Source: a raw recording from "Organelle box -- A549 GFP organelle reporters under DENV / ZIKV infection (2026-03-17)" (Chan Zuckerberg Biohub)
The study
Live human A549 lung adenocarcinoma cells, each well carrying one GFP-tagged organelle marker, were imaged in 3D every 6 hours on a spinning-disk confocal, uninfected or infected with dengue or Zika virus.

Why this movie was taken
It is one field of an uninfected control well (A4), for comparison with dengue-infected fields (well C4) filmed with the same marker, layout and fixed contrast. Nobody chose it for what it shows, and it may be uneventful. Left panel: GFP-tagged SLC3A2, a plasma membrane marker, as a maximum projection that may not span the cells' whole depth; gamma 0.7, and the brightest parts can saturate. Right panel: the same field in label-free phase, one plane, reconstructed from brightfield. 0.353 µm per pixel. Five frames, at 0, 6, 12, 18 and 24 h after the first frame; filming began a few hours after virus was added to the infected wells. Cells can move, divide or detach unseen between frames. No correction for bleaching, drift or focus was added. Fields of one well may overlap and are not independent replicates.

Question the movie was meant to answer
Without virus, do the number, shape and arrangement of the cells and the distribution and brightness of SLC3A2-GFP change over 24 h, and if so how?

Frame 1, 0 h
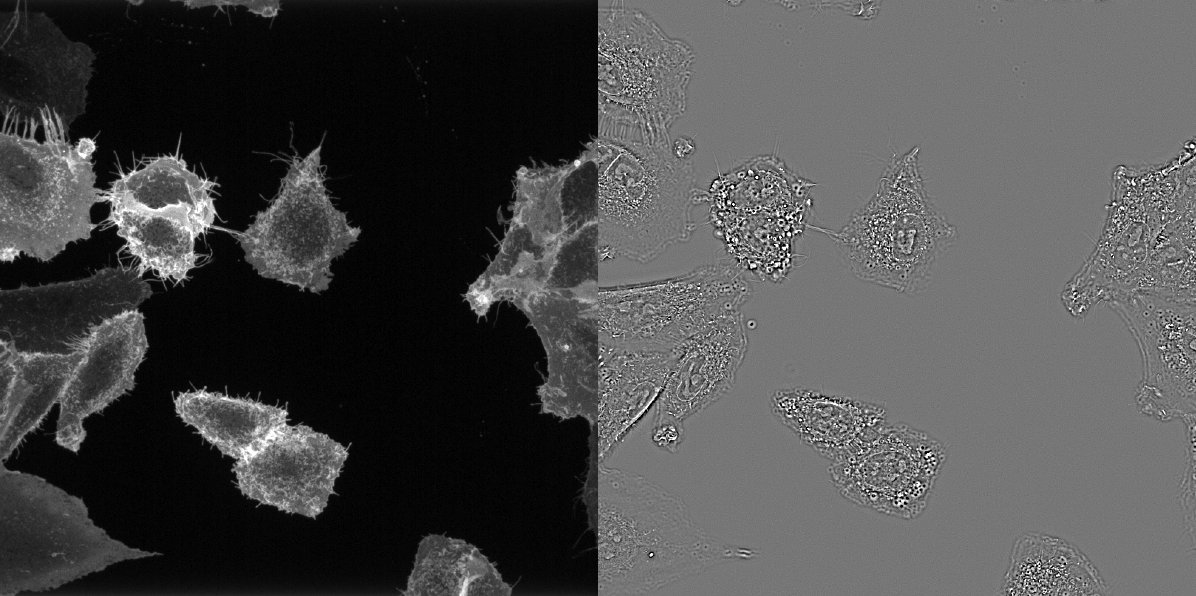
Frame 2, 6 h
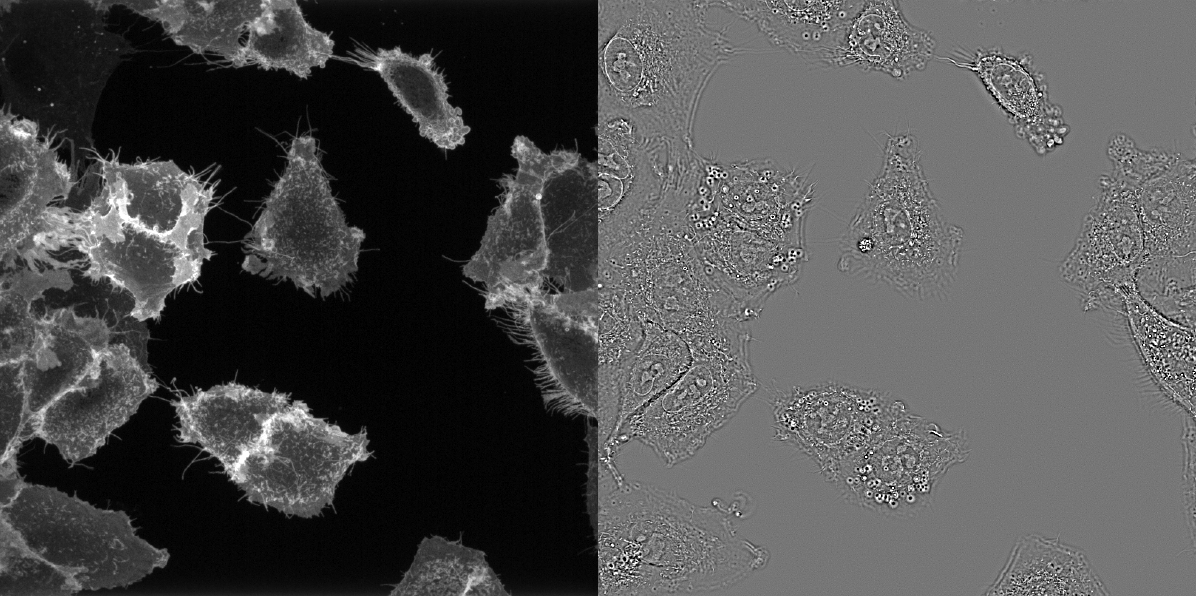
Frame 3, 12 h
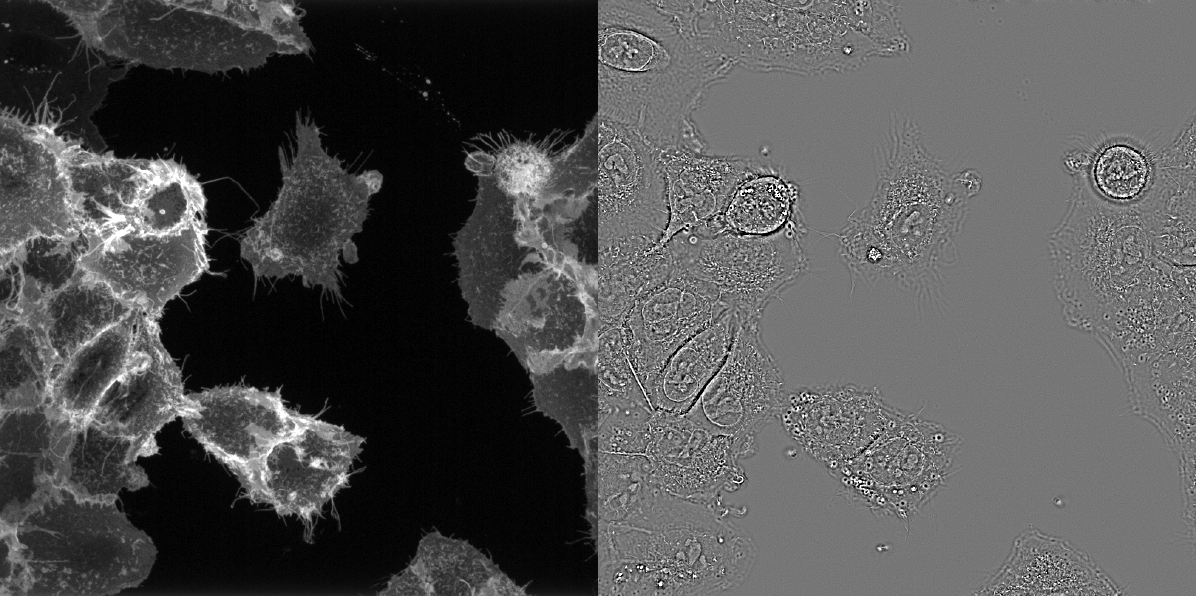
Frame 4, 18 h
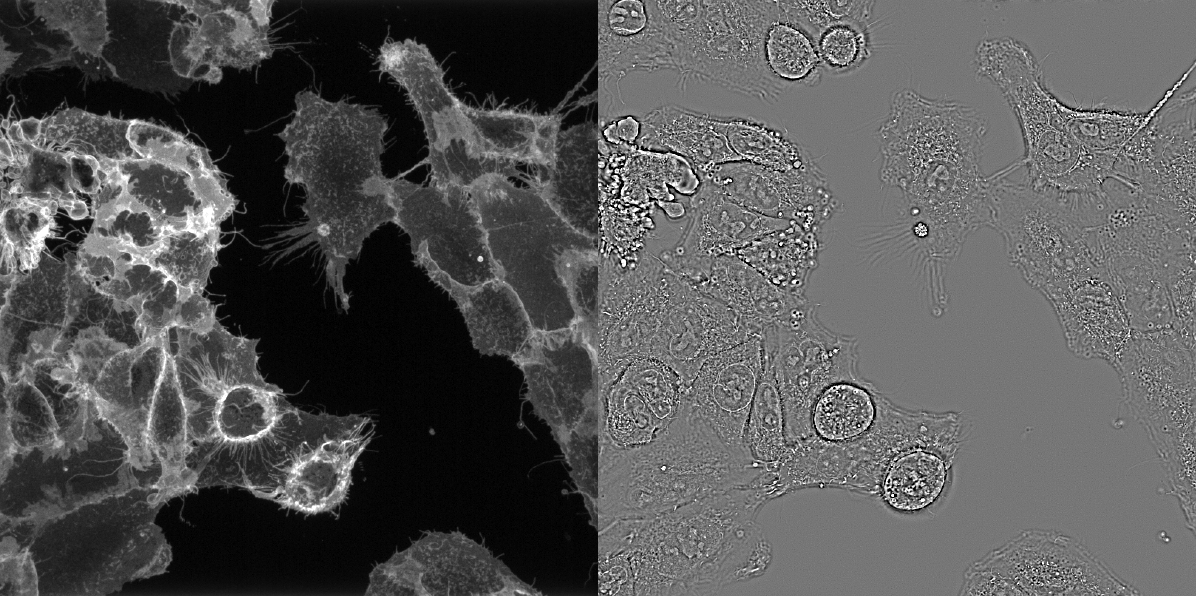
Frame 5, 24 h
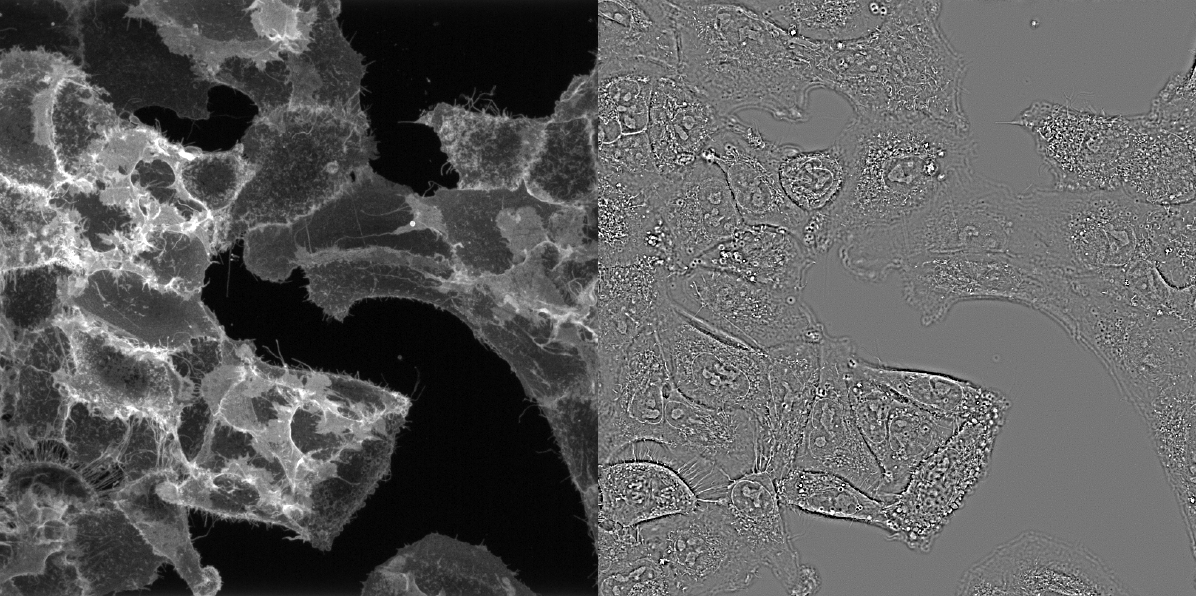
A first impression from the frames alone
A single refractile body with an SLC3A2-rich coat appears on the triangular cell and seems to travel with it for 18 h. Seen: from 6 h, phase shows one compact, dark, refractile body on this cell that is not evident at 0 h. A local SLC3A2-bright spot or ring lies at about the same place at 6, 18 and 24 h, and less distinctly at 12 h. Its position moves with the cell when the cell relocates, and by 24 h it lies near the nucleus, so it is unlikely to be debris fixed to the substrate. Known: epithelial cells can bind and engulf apoptotic fragments, and large macropinosomes or phagosomes carry plasma membrane proteins. Inference: the body may be a captured cell fragment or extracellular vesicle moving from edge to centre, or a long-lived vacuole. If it is inside, SLC3A2 is being kept on an internal compartment for hours. The earlier notes did not describe it. Identity between frames 6 h apart is assumed, and a projection cannot separate inside from on top.

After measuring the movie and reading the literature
One membrane-coated particle rides one cell for hours
On one uninfected cell, a particle about 4-5 micrometres wide with a bright membrane coat appears between 0 and 6 h and moves with the cell until at least 18 h, and probably 24 h; it is most likely an ordinary cell fragment that the cell caught, though the capture itself was not seen.

Three things could not be tested: whether the body is inside the cell, where it came from, and how it arrived. The count is one body on one cell.

Seen. An isolated triangular A549 cell in an uninfected well has no such body at 0 h. From 6 h a round, granular, refractile body lies on it. It is the best phase match in the frame at 6, 12 and 18 h. A concentric SLC3A2-GFP signal accompanies it in four of four later frames, 2.3-3.2 times the surround and without saturation, and is each time the best ring match in the field. It is 4.0-4.6 um wide. When the nucleus moved 18 um between 12 and 18 h, the body moved 19 um, so it was not fixed to the glass.

Evidence against parts of the first reading. The body did not travel steadily inward: it was 13, 17 and 18 um from the nucleus, then 11 um at 24 h. At 24 h its phase score fell to 0.46, so the last link is less sure. A simple hollow-centre ratio is no better than 14-23% of random sites after 6 h; "coat" rests on concentric enrichment.

Explanation, inferred, about 75%: a shed fragment or large vesicle with its own tagged membrane was captured. Support comes from one of five other movies. In well B4 a free 5.1 um vesicle already has a sharp SLC3A2 ring at 0 h, and a smaller ring lies on a cell from 6 h. The free ring shows that no host coat is needed. That the two are one object is uncertain: it needs a move of about 33 um and shrinkage. That series also faded steadily, from 42 to 8 units, whereas the main body held 53 to 46 until 18 h and then fell to 27. Long retention is thus a single case.

Surface-bound or engulfed stays open. A published smooth muscle line loses a host membrane marker from phagosomes over a short chase, which weakly disfavours a host-made coat. A bridge from neighbouring cells meets the same corner at 0 and 6 h, but transfer along it was not seen.

The maximum projection can merge heights and fill in a ring, but it could not create the matching body in the separate phase plane.

The record mentions none of this and has no paper. The nearest paper opened, PMC6639393, shows midbodies internalised by HeLa cells and often still visible after 16 h. What is left as new is one SLC3A2-coated example in untreated A549 cells: real, but of modest interest.

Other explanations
Inside or on top are sub-cases of the best explanation, and the data do not choose: on the dorsal surface about 40%, engulfed about 35%. For surface: GFP retained to 18 h; crisp in phase over the thin lamella. For engulfed: nearer the nucleus and about half the GFP at 24 h, with no field-wide dimming; neither is specific.
Host-made vacuole or macropinosome with retained SLC3A2: about 10%. Against: dense granular contents, abrupt appearance. For: the coat is concentric, and a projection cannot exclude it.
Midbody remnant or migrasome: about 8%. For: a thin bridge from the bright pair meets the same corner of the cell at 0 and 6 h. Against: 4-4.6 um exceeds the 0.5-3 um quoted for migrasomes; midbody remnants are 1-2 um (established knowledge).
Unrelated bodies at successive times, or other: about 7% for 6-18 h. The 18-24 h link is separately less sure (about 15% wrong).
Debris fixed to the glass: rejected, because it moves with the cell. Imaging artefact: unlikely, because two independent channels agree.

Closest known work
Nearest opened: PMC6639393 (passages). HeLa cells internalise midbodies; 57% of 14 were still visible 16 h after feeding. Same: a cell-derived fluorescent particle kept for many hours by a cancer epithelial cell. Differs: purified midbodies fed to cells, internalisation shown, label in cargo.
PMC3485219 (opened): smooth muscle phagosomes lose a plasma membrane marker over a short chase. Differs: proven inside, minutes scale, other cargo.
PMC11473597 (opened, passages): migrasomes, 0.5-3 um, may be engulfed or adhere to a cell surface. Differs: size and origin.
PMC7448217 (opened, passages): airway epithelial cells engulf apoptotic cells. PMC6796833 (opened, passages): NIH3T3 cells engulf dying peers. Neither tracks an SLC3A2-coated body.
PMC5712531 (not opened; abstract): review of engulfment by epithelial cells. PMC10093843 (not opened; abstract): melanoma vesicular bodies of 0.5 to over 10 um.
Left as new: only this individual example, with an SLC3A2 coat in untreated A549 cells.

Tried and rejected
Steady edge-to-centre travel: rejected, since distance to nucleus rose from 13 to 18 um before falling to 11 um. Nuclear centres in a check were misplaced (notably at 18 h) and were replaced.
A hollow shell proven by ring/core ratio: not supported after 6 h.
Coat indistinct at 12 h: not so; enrichment 2.5, ring score 0.81.
Bleaching as cause of dimming at 24 h: not supported by field foreground, but a growing, crowding field is an imperfect control; focus or height is not excluded.
Long retention as a general property: not supported, as the second series faded steadily.
Template counts as prevalence: rejected; phase hits were mostly nucleoli and GFP hits mostly ruffles and junctions.
Tracing the body to bright protrusions at 0 h: not possible.
Could processing make it? The maximum projection can merge objects at different heights and hides inside versus outside; it can also fill the ring's centre. It cannot make the matching body in the separate phase plane. Gamma was undone before ratios; downsizing limits ring detail. Only five frames exist, so continuity is inferred.

